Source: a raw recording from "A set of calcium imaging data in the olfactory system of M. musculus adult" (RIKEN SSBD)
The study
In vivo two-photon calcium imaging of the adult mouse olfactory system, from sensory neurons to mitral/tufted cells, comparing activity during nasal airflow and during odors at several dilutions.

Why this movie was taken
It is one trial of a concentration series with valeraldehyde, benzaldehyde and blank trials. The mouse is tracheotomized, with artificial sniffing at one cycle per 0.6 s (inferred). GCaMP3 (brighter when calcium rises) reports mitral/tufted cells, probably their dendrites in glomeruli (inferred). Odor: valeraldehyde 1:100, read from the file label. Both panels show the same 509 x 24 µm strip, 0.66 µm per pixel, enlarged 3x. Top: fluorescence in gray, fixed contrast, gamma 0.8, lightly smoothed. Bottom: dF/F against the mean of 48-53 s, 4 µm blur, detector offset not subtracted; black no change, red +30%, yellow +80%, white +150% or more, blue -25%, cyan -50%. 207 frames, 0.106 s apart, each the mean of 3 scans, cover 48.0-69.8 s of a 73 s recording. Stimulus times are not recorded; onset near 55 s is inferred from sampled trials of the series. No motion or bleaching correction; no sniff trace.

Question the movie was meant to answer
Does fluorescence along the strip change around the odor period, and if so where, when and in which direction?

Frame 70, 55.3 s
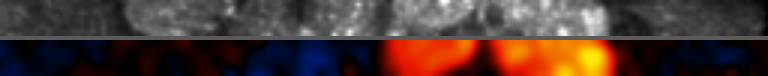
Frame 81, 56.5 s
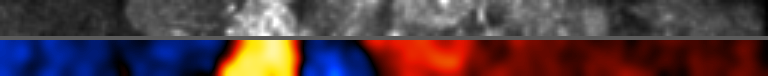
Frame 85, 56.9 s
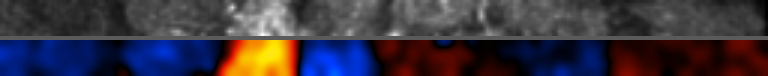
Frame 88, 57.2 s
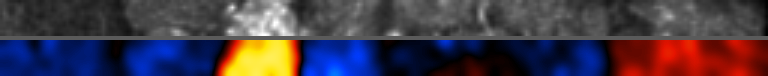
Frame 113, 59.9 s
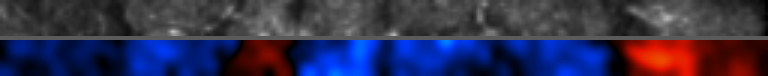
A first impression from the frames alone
First odor responders are cut short and then held below baseline while the stimulus is probably still on. Seen: both domains surge at 55.3 s, crest by 55.4-55.7 s, reach or pass below their means by about 57.2 s, and stay low with little sniff swing until about 62 s (the neighbour for longer). The late domain keeps pulsing through this time, so sniffing and probably odor continue. The earlier comparison found the same domains pulsing for about six seconds at 1:8100. Inference: high concentration recruits fast inhibition, presynaptic GABA-B feedback, receptor adaptation, or depolarization block. The fall below baseline and loss of airflow pulses go beyond simple adaptation to odor.

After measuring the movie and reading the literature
Strong odor briefly excites, then silences, sensitive glomeruli
In one mouse, a strong odor made two early-responding relay units of the smell system flare for about a second and a half and then lose their normal airflow rhythm while the odor was apparently still on; in the one weak trial of the same odor both kept firing for about six seconds.

Cause is untested: no sensory terminals, glutamate or GABA-B block were recorded, and each stimulus has one trial in one mouse.

What is seen is clear. Each glomerulus except C pulses plainly with artificial sniffing before odor. Valeraldehyde 1:100 makes the broad domain (F) and the central glomerulus's neighbor (E) surge at 55.3 s to +129% and +161%. They cross their own baseline at 56.8 and 57.1 s, then sit at -19% and -30% until about 61 s with pulses at 6-8% of normal. The blank shows no silencing. Saturation, drift and averaging do not explain it. One correction concerns depth: F and E began this trial 24% and 18% brighter than in the other trials, and F's 'suppressed' level equals its usual rest. The firm finding for F is lost pulses.

The odor was probably on for about six seconds, since several responses end at 61-62 s and the blank has a step of that length in D. No valve trace exists.

Across 28 region-odor pairs, 13 surge above +80% and 4 of these are silenced during odor: E in 3 of 3 stronger trials and F in 1 of 3. At 1:8100 it is 0 of 4. So silencing depends on glomerulus, odor and dose in this small set.

E's silence outlasts the odor in 3 of 3 stronger trials, while D pulses again by about 61 s in both 1:100 trials. I favor lost sensory drive in E, by adaptation or depolarization block (about 50%). The first reader argued that falling below baseline and losing airflow pulses goes beyond simple adaptation. It need not: resting pulses are themselves airflow-driven, and sensory neurons unable to fire would lose them. Against this, B and D go silent with no surge, and F is released together with them at about 61 s. Inhibition therefore acts here too, and may explain F; as the whole explanation it is about 33%.

The kind of result is known. PMC8059884, the nearest paper opened, reports glutamate signals that adapt strongly and lose sniff coherence at higher concentration. PMC4585128 summarizes a peripheral origin shown by Lecoq and colleagues; PMC11908152 gives the inhibitory view. The likely source paper could not be read.

One loose end: in 3 of 3 strictly silenced, surging pairs that resume, pulses return 0.44-0.49 cycle out of step, while B and D return in step. But B at 1:8100, after a surge and weaker silence, returns in step, and E's shift is already present during its surge. It may be odor phase, not recovery. Repeats of the series and sensory-axon imaging would decide.

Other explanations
- Bulbar inhibition alone (periglomerular, short-axon or granule cells, including presynaptic GABA-B): about 33%. For: B and D silenced with no surge; F, B and D released together at odor end. Against: E stays silent 3 s or more after the inferred odor end in 3 of 3 stronger trials while D has recovered in the two 1:100 trials. Slow intraglomerular feedback in E is not excluded.
- Receptor-level inhibition by odor in unexcited glomeruli: likely contributor for A, B and D, untested.
- Depolarization block of mitral/tufted cells: about 5%. Calcium should stay raised; it falls (established reasoning plus).
- Odor pulse of 1-2 s: about 3%. F (benzaldehyde), G, and E and F (1:8100) stay excited to 61-62 s.
- Motion, focus, bleaching or blood absorption: about 2%. Sharp borders, opposite signs in neighbors, recovery.
- Calcium undershoot after a large transient: about 5% as sole cause; cannot silence B and D, which did not surge.
- Raised pre-odor state of E and F in this trial exaggerating the drop: real for the depth, but it does not explain lost pulses.

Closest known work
NEAREST OPENED: PMC8059884 (Figure 4 from its text and legend). Glutamate imaging on mitral/tufted dendrites in mice: regular inhalation-driven transients at low concentration become highly adapting at higher concentration in many glomeruli, and coherence with inhalation falls from 0.86 to 0.56 between 1x and 10x. Biphasic excitation-suppression occurs in 3.5% of pairs; overt mitral/tufted suppression often comes with glutamate below baseline. Same: dose-dependent collapse and loss of sniff coupling. Left as possibly new: loss of resting airflow pulses, E's silence after odor, and the pulse phase on return; the passages I read do not report these.
- Lecoq, Tiret and Charpak 2009 (PMC6666444; tried, not open). Known only through PMC4585128: fast adaptation of the glomerular response at high concentration in rats is peripheral; field potentials.
- PMC4585128 (opened). Mitral/tufted GCaMP2 habituation after 30 s odor from reduced sensory input, nerve-evoked responses intact. Longer exposure, slower recovery.
- PMC11908152 (opened). Non-monotonic mitral/tufted glomeruli attributed to inhibition and stated not to be rapid adaptation. A rival view.
- PMC12236928 (opened). Early glomeruli suppress later ones within a sniff; lateral rival, shorter time scale.
- PMC7335155 (opened). Antagonism among odors in sensory neurons.
- PMC6397952 (opened). Mitral/tufted cells signaling falling concentration; related to the rebound.

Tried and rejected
Rejected: short stimulus, display saturation, repeated frames and drift. Tested whether silencing is unique to first responders: it is not (B and D). Tested whether it is unique to 1:100: E is also silenced at benzaldehyde 1:900. Threshold test for silence at 15, 25 and 35% of pre-odor amplitude: 9, 10 and 15 of 35 region-trial pairs, with E in three trials and F in valeraldehyde 1:100 present at all three. F at benzaldehyde 1:100 goes flat only after odor end (about 64-67 s), not during it. Absolute floors: E bottoms at 0.172-0.192 in all four odor trials although its baselines run 0.236-0.289, compatible with a common activity-free level but not decisive because the detector offset is unknown. An earlier draft called silencing of C established and said B resumed pulsing in benzaldehyde 1:100; both were dropped (C's resting pulses are too small; B was excited in that trial).

